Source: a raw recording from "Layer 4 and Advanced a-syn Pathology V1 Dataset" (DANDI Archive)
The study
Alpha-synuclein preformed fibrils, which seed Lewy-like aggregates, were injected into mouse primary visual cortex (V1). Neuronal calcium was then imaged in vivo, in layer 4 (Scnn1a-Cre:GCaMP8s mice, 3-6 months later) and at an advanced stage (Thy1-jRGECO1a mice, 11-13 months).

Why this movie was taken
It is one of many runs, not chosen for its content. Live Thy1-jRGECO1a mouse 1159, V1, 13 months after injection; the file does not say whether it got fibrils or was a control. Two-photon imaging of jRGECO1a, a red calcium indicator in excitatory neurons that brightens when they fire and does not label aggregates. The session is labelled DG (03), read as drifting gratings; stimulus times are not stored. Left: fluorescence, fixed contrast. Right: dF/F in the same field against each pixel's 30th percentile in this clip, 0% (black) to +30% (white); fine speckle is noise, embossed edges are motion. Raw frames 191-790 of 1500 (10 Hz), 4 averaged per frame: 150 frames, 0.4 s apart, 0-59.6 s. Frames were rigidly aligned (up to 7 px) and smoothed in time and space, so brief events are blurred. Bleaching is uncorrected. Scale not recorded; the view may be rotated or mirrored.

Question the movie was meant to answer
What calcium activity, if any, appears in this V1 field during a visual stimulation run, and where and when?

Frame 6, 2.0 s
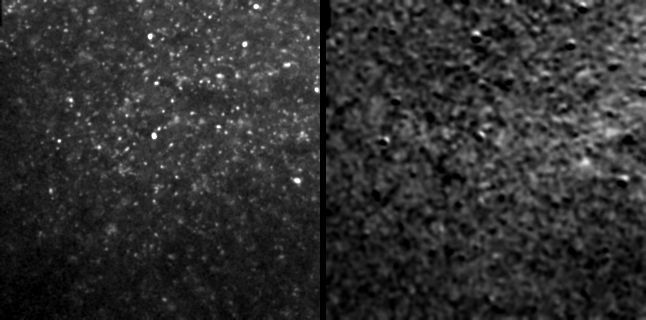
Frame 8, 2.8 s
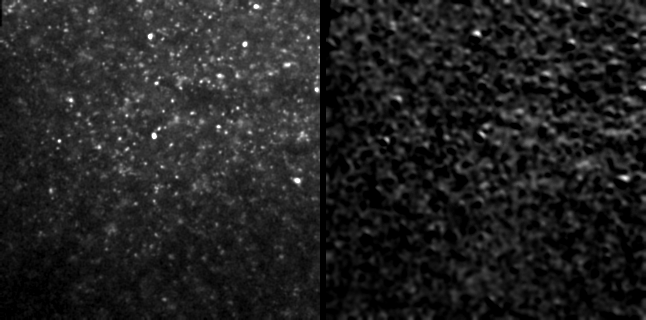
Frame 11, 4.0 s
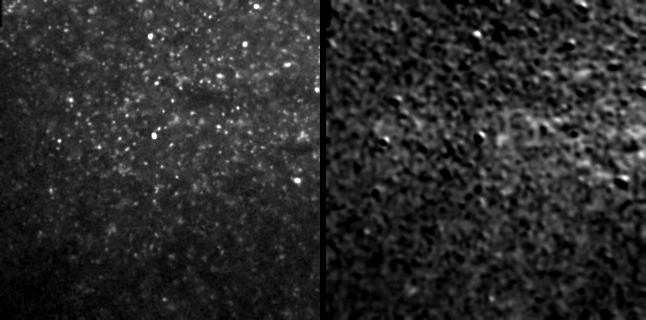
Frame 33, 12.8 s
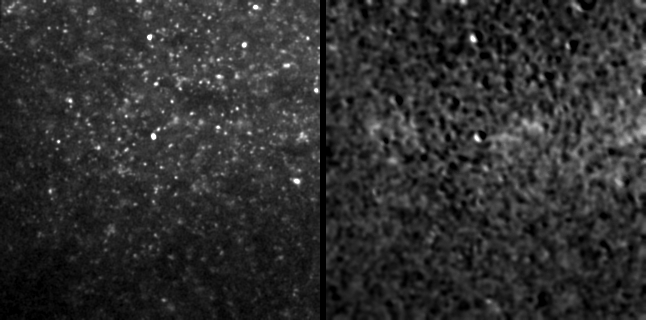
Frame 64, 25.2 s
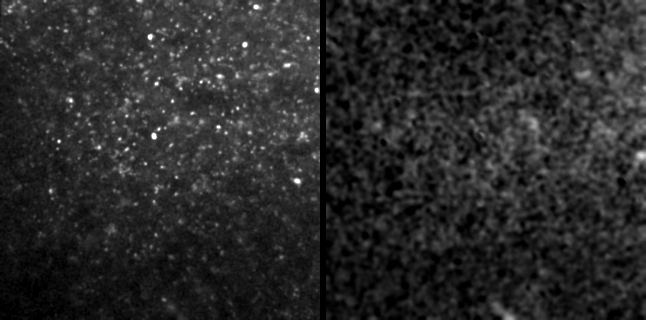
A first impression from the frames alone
The pattern of which sites join may repeat after about 32 s, i.e. every eight bouts. Seen: the two sharpest flares of the bright-tissue site are at 13.6 s and 45.6 s, 32 s apart. The edge site is weak or absent near 1.6, 13.2, 33.6 and 45.6 s, and strong near 9.6, 21.2, 25.6, 41.6, 53.2 and 57.6 s. Bouts 1/9, 3/11, 4/12, 6/14 and 7/15 therefore agree, while 5.2 versus 37.6 s disagrees and 49.6 s is spoiled by movement. The far site stays visible on the trailing side of the bout at both 10.0 and 42.4 s. Inference: eight conditions of 4 s each in a fixed order would give a 32 s super-cycle, so the changing membership could be stimulus selectivity rather than random turnover. Caution: there are only about two passes, the comparison was made by eye after the fact, and the far site (bright near 21.2 s, silent at 53.6 s) and the interior site break the pattern.

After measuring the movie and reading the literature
Visual responses may repeat every eight bouts
Activity in this mouse's visual cortex rises every 4 seconds in step with the recording clock, but only a weak, filter-dependent sign was found that the same sites join again eight bouts (32 s) later, and it was significant in one of three other grating recordings.

Whether this cortex saw eight stimuli in a repeated order is not settled. The full recording and stimulus log would decide it, and neither was available. After correction for the lags examined, lag 8 is not significant in this clip (p = 0.12), nor in the three independent grating runs pooled (p = 0.19).

What is firm is the volley itself. The field brightens every 4.0 s. In 4 of 4 grating runs from three mice, cut at unrelated points, 40 raw frames is the best of 37 periods, weakly in one run. Peaks fall 0.5-0.8 s after a multiple of 4 s from recording start. In 0 of 2 spontaneous runs is that so. That a visual stimulus causes it is inferred, with confidence.

The reader's edge-site list is mostly right, but the bright-tissue site's strongest flares are not the pair 32 s apart. Agreement above and below the median eight bouts apart is 3/7, 4/7 and 3/7, which is chance. The sites had also been chosen because they seemed to fit.

I therefore placed 60 sites automatically and compared lag 8 with lags 7 and 9, because detrending inflates all long lags even in spontaneous runs. In this clip 5 of 7 pairs are positive and single-lag p is 0.02. It survives other detrending and loss of the moving bout, and is absent between bouts, but a coarser filter abolishes it. In mouse 1127, which did not suggest the idea, 5 of 6 pairs are positive and lag 8 survives correction (p = 0.011). It does not hang on a few cells, although one between-bout variant was also positive. Mouse 1161 (5 of 7) is not significant, and the second run of mouse 1159 (3 of 7) shows nothing. Across the three independent runs lag 3 does as well as lag 8. Field-mean amplitude fits favour other cycle lengths in two runs.

Averaging and smoothing act over about a second and cannot make a 32-s repeat. The 60-s excerpt can: with six or seven pairs, a chance match is the chief risk.

I put an eight-condition fixed order at about 50%, random turnover or randomised order at about 38%. If the repeat is real, tuning explains perhaps 10-20% of bout variance. None of it would surprise: Thy1-jRGECO1a mice show tuned V1 responses to eight directions (PMC6181368), and gratings are often shown in a fixed sequence (PMC8397766). The injection arm is not recorded, so nothing here speaks to fibril pathology.

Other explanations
1) Random turnover or randomised order, no 32-s cycle (about 38%). For: named sites at chance; 2 of 3 other DG runs without a significant excess; independent pooled result not significant after lag correction. Against: 1127 alone, off-phase loss in the main clip.
2) Repeated order of another length (about 9%). For: lag 3 pools as well as lag 8 in the three independent runs; field-mean fits favour K = 5 in 1161 (p = 0.018) and K = 5-6 in the second 1159 run (0.024/0.034), and K = 4 reaches p = 0.048 in 1127 against 0.074 for K = 8. Against: main reaches p = 0.03 only at K = 8, and lag 8 has the largest contrast in main and 1127.
3) Motion recurring every eight bouts (under 3%). For: residual shifts to 0.45 px; one axis in 1127 has lag-8 product 0.44. Against: that axis has 0.48 at lag 7; in the main clip lag-8 products are -0.09 and -0.59, and dropping the moving bout does not weaken the result.
4) Intrinsic 4-s oscillation or pathological synchrony as the source of the bouts (about 3%). Against: phase tied to recording start in 4 of 4 DG runs, not in 2 of 2 spontaneous runs.
5) Processing. Detrending raises all long lags, even in spontaneous runs, hence the neighbour contrast. Four-frame averaging and 1-2-1 smoothing act over about 1 s and cannot create a 32-s recurrence, but they blur neighbouring events. The 60-s excerpt leaves 6-7 pairs per run, so a chance match is the main risk. The single plane, rigid alignment and 8-bit decoding limit site identity.

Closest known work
Nearest: PMC6181368 (passages opened): Thy1-jRGECO1a mice, V1, 1 Hz gratings in eight directions, tuned cell subsets, five-trial averages. Same indicator, area and probable stimulus; differs in anaesthesia, known stimulus times, no fibrils.
PMC8397766 (passages opened): V1, 12 grating directions shown in order, eight repeats, stable cell responses. Same fixed-sequence logic; differs in 12 directions, 2 s plus 4 s gray, GCaMP6s.
PMC9981605 (passages opened): random v rotating grating sequences in V1; order matters, no 32-s cycle tested.
PMC8643497 (passages opened; a check found no grating passages): fibril-seeded mice, somatosensory cortex, raised activity and synchrony.
Left as new: only an inferred protocol for this dataset (4-s trials, possibly eight conditions).

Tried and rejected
Named-site order shuffle (p = 0.05/0.009): circular. Raw pixel lag means: long lags high in spontaneous runs too. First robustness run failed on an empty baseline, redone in a check. Matching cells between the two 1159 DG runs: different fields or planes, best image correlation 0.08. Coarser 4/20 px filter: main-clip effect lost. Cross-run profile by trial modulo 8: unplanned, spontaneous profiles also matched, so not relied on. Pooling the three independent DG runs: fails lag correction, lag 3 equal. Not runnable: full 1500 frames, stimulus log.

